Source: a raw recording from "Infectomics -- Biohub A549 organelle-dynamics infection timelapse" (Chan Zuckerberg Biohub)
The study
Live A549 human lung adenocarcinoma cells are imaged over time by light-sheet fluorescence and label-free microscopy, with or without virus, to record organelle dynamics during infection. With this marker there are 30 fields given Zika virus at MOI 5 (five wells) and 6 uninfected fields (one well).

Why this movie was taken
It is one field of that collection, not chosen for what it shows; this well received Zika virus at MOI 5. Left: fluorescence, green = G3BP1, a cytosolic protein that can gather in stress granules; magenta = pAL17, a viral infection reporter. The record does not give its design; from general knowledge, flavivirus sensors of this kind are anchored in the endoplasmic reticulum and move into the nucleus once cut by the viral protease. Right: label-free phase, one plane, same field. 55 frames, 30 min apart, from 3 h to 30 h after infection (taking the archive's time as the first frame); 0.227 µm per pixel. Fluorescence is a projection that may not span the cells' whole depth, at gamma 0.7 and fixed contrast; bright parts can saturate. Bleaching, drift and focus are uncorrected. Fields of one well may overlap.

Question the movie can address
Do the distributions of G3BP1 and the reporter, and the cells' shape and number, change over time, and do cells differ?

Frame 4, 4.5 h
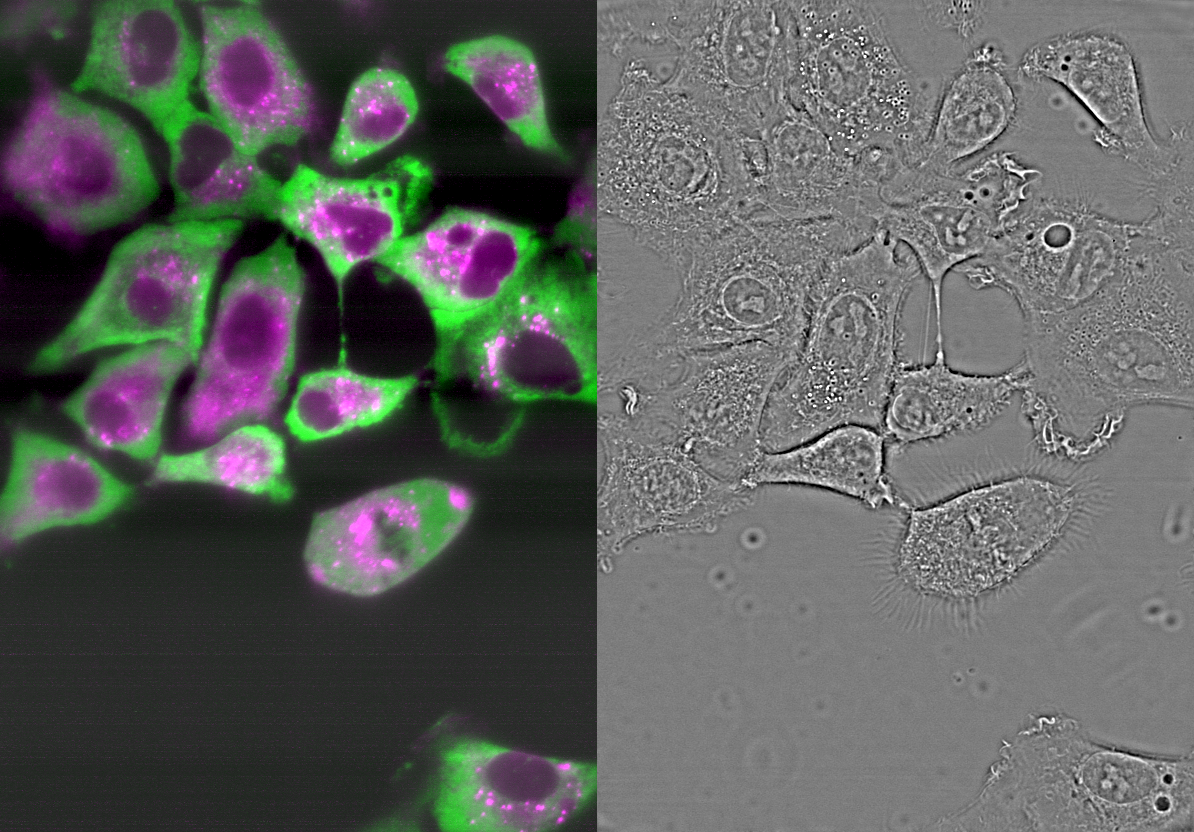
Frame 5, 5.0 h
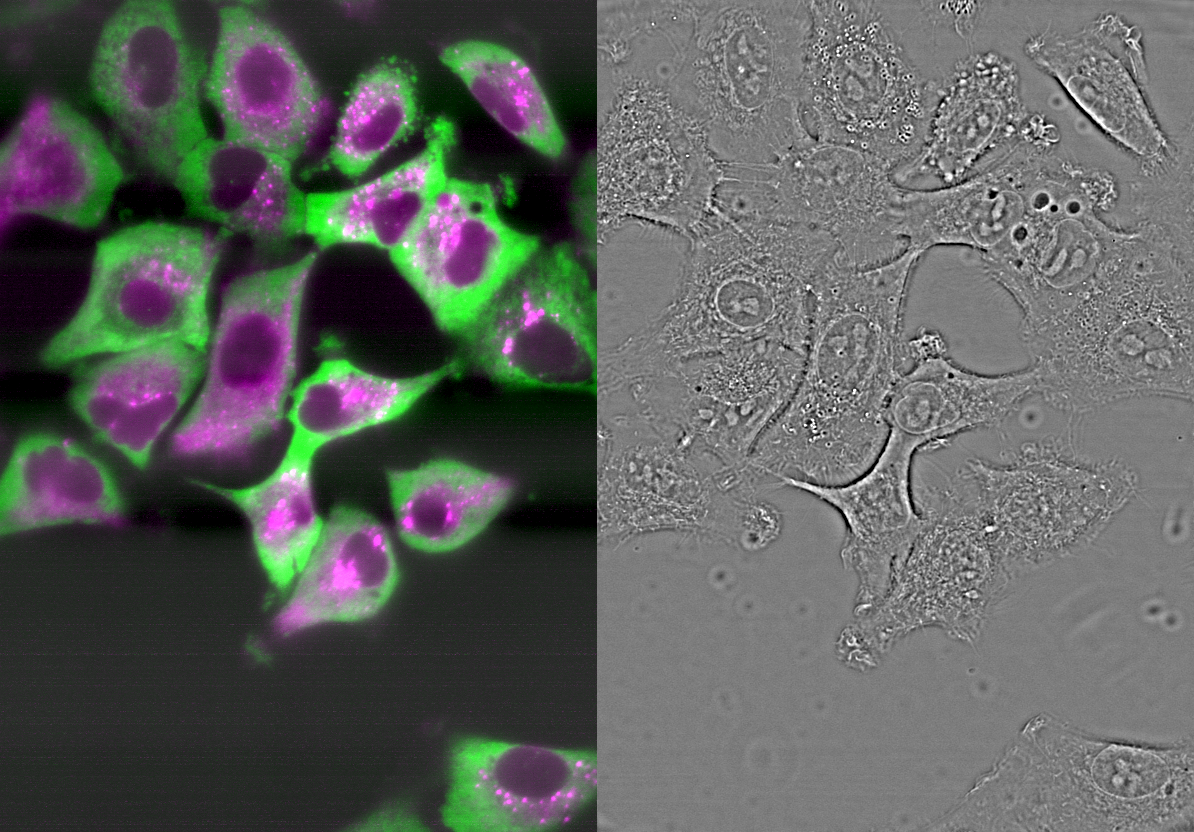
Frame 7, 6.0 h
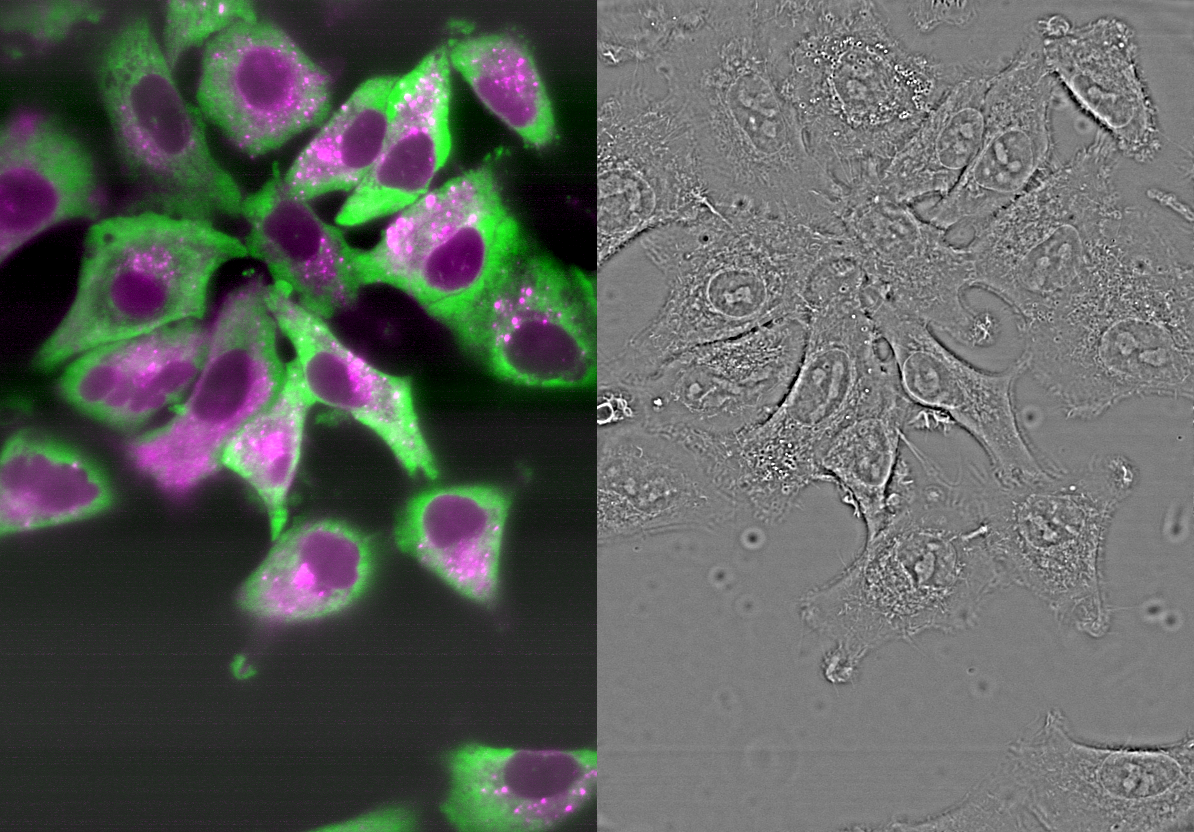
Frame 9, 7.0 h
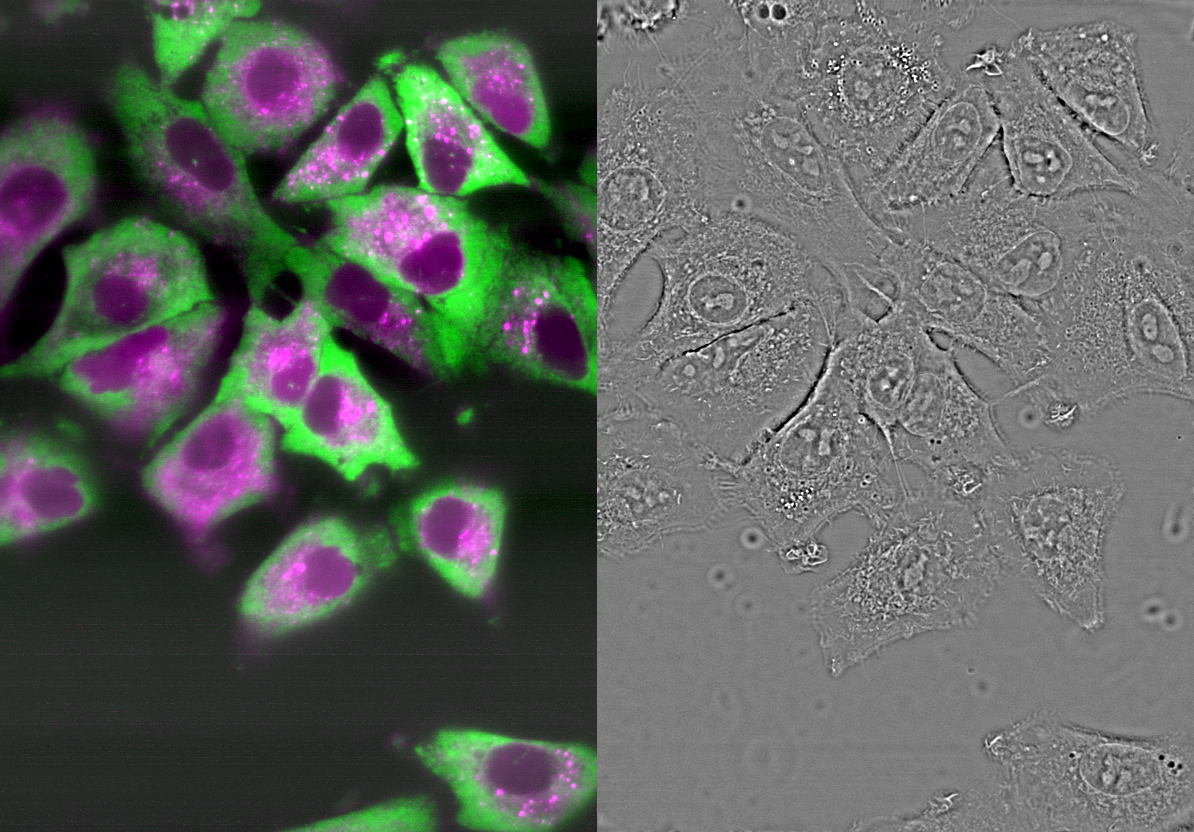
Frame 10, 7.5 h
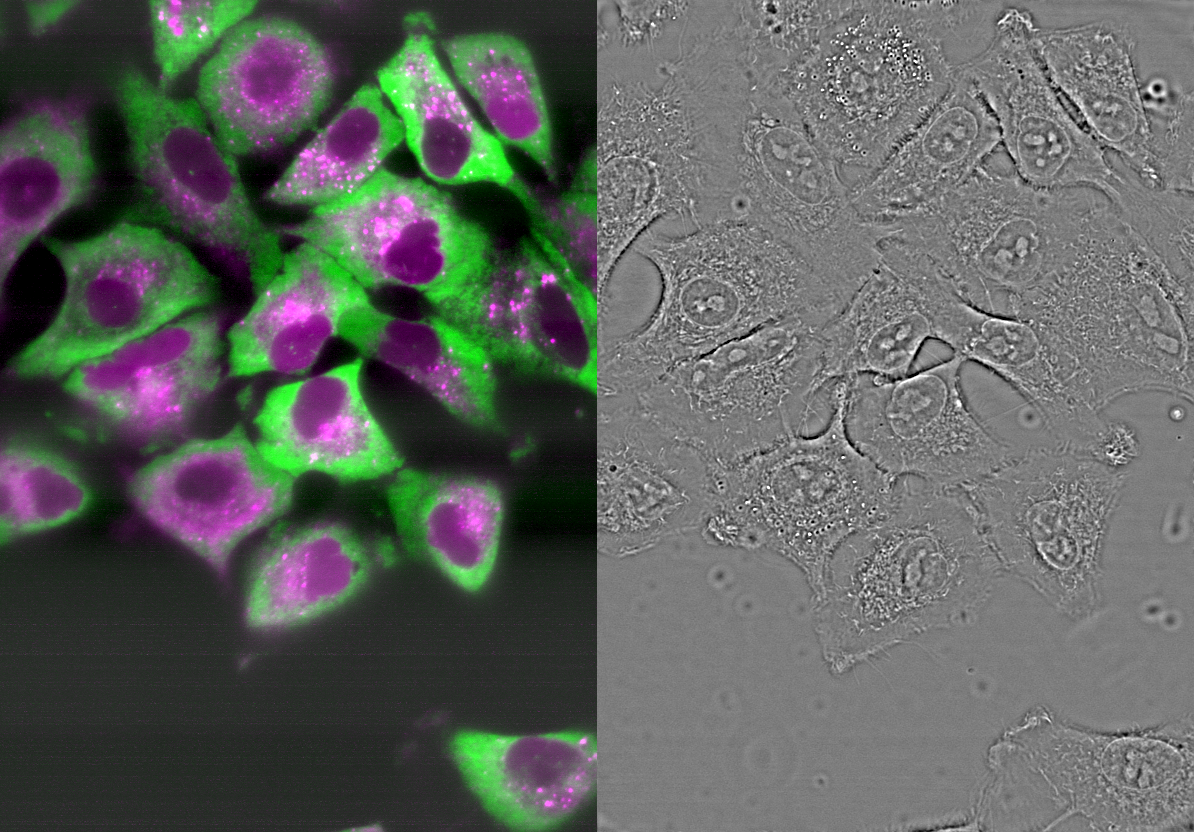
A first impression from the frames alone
Sister cells appear to share the timing and type of response. Seen: one pair gives the first two deaths (15 and 16 h). Another gives the first two clear granule cells (9.5 and 13 h), which later clear and re-form granules at similar times. The third gives two late nuclear reporter gains (from about 23.5 h). Nearby unrelated cells differ by many hours. Inference: sisters may inherit similar amounts of incoming virus, receptor or antiviral state, so fate may be partly set before the response is visible. There are only three pairs, and sisters stay close, so local spread could mimic inheritance.

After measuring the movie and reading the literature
Newborn sister cells mostly share Zika infection outcome
In 22 of 25 pairs of sister cells born after Zika virus was added to lung cells, both sisters showed the infection signal or neither did at one chosen time, but they switched on within an hour and a half of each other in only 6 of the 9 pairs where this could be timed, and in one pair death came hours apart.

Three cells in this Zika-treated field divide in the first hours of filming, and the first reader proposed that their daughters share the timing and type of response. I retraced the lineages and found the divisions sound.

Two needed tests are missing. Sister ratios were not measured in uninfected wells, so part of the graded similarity may exist without virus; and nothing here measures viral RNA or host state, so the mechanism is untested.

Pair A gains nuclear reporter at about 8.5 h and supplies the first two deaths, at 15 and 16 h. Pair C gains it at 24 and 25 h. Pair B is looser: reporter at 7.5 and 10.5 h, first granules at 9.5 and 13 h, one sister dead at 24.5 h and the other intact at 30 h. The reported events are there, but shared timing fails for death and first granules in B.

Over 25 pairs in five infected fields, both sisters had the same yes/no reporter state in 22, and were more alike than unrelated cells no farther away in 18 of 21 testable pairs. Counts against: 20 of 25 with the nearest cell only, and 6 of 8 and 7 of 10 among pairs with both sisters positive. Sisters in one B6 pair end differently.

Timing is weaker. In seven pairs from two fields onsets differ by about 1 h, against nearly 5 h when shuffled; without pair C the test is borderline and depends on threshold. Two further pairs differ by 3-3.5 h, leaving 6 of 9 within 1.5 h.

The simplest explanation, inferred, is that infection or its absence was settled in the mother, since virus was added before every filmed division. Several late-dividing mothers were still negative by eye and their daughters mostly stayed so, which makes that class nearly automatic. Inherited host state is possible. Pair C may instead reflect second-round infection from dying pair A, which touched its territory 8-10 h earlier.

Projection, saturation and shared cell shape could make sister ratios alike, and automatic neighbour nuclei are noisier than manual sister tracks; a manual-only comparison keeps the difference (0.14-0.53 against 0.91), though only 0.47 between early-infected families.

The record has no paper. The nearest paper opened, PMC6299096, shows sister similarity beyond proximity under cisplatin. What remains new is a Zika reporter example in 25 pairs. I judge it a real but largely expected effect. Pairs within a field are not independent.

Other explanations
1) Inherited host state (receptor level, antiviral state, cell-cycle phase). FOR: sister fate similarity without virus is documented (PMC6299096); pair C gains the reporter about 15.5 h after birth. AGAINST: nothing here measures host state. About 35% as a substantial contributor.
2) Local spread or shared position. FOR: pair C lay 28-60 µm from pair A at frame 24, and A's dying cells touched C territory at 15-16 h; C turned positive 8-10 h later, about the reporter latency. AGAINST: infected N4 was 16-22 µm from both C cells at 12.5 and 14.5 h and they stayed negative about 10 h more (this delay could also fit slow infection from N4); over all fields distance-limited unrelated cells are less alike in 18 of 21. About 15% as the general cause, about 40% for pair C.
3) Chance plus a crowded onset window. FOR: without C the timing test is borderline (p 0.03-0.08; 0.34 at threshold 2.0), and n and h differ by 3-3.5 h. AGAINST: the ratio comparison. About 40% for the timing claim; under 5% for the similarity claim.
4) Measurement. Could projection, averaging or excerpting make it? Reporter above and below the nucleus adds to the nuclear signal in a projection that may not span the cell; sisters share height, shape and reporter level, so their ratios could agree without virus. This could inflate the graded difference. It is unlikely to make dark nuclei turn bright. Saturation caps bright cells, making positive pairs look alike. Sister centres come from manual tracks, neighbours from imperfect automatic segmentation, which adds noise to neighbours only. AGAINST: a manual-only comparison still gives 0.14-0.53 within pairs against 0.91 across. Frames are 30 min apart, so gaps of one frame are unresolved. About 15% that measurement creates most of the graded effect.

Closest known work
Nearest opened: PMC6299096 (passages): colon cancer cells under cisplatin; sister fates alike, and unrelated cells at similar distances less alike. Same comparison and conclusion; differs in stimulus (drug, not virus) and readout (division and death). Left as new: only that the yes/no Zika reporter state follows the same pattern, in 25 pairs.
PMC5850402 (opened at passages): A549 with a Zika NS4B-NLS-GFP reporter; nuclear gain first at 8-9.5 h, more than half of the cells dead within 16 h of it. Matches the early onsets; no sister comparison in the passages found.
PMC9640912 (opened at passages): dengue reporter in U2OS; no sister or daughter passage found.
PMC6570482 (opened at passages): HSV-1 single-cell variability and cell-cycle effect; no sister passage found.
PMC6039982 (not opened; abstract): A549 pedigrees under a marine toxin show lineage correlations; no virus.
PMC6418128 (not opened; abstract): sisters share transcriptional activity; no virus.

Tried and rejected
Against the reading: pairs a, d, e, n, o fail one or both neighbour comparisons; i, E, u are split at the cut-off, E and u near it; n and h differ by 3-3.5 h in onset and were not in the shuffle test; pair i crosses 1.4 at frame 38, dips, and is above 1.7 from frame 52; r1 gave one-sided crossing at frame 22 that fell back; timing p 0.34 at threshold 2.0 without C.
Method: automatic granule index failed. First neighbour comparison (24 of 25 pairs) averaged sisters but not neighbours and was not distance-limited; replaced by a check. The 22 of 25 yes/no count comes from a check. Left out: C5 events s and t, D5 event q, B6 event l (sister lost or identity unclear); t may be a pair with different fates, since the right cell nears the field edge. B5 pair g traced but not measured. Track f (upper) reached the image edge.
Not run: uninfected sister ratios, independent re-tracking, the other 25 infected fields, viral RNA.

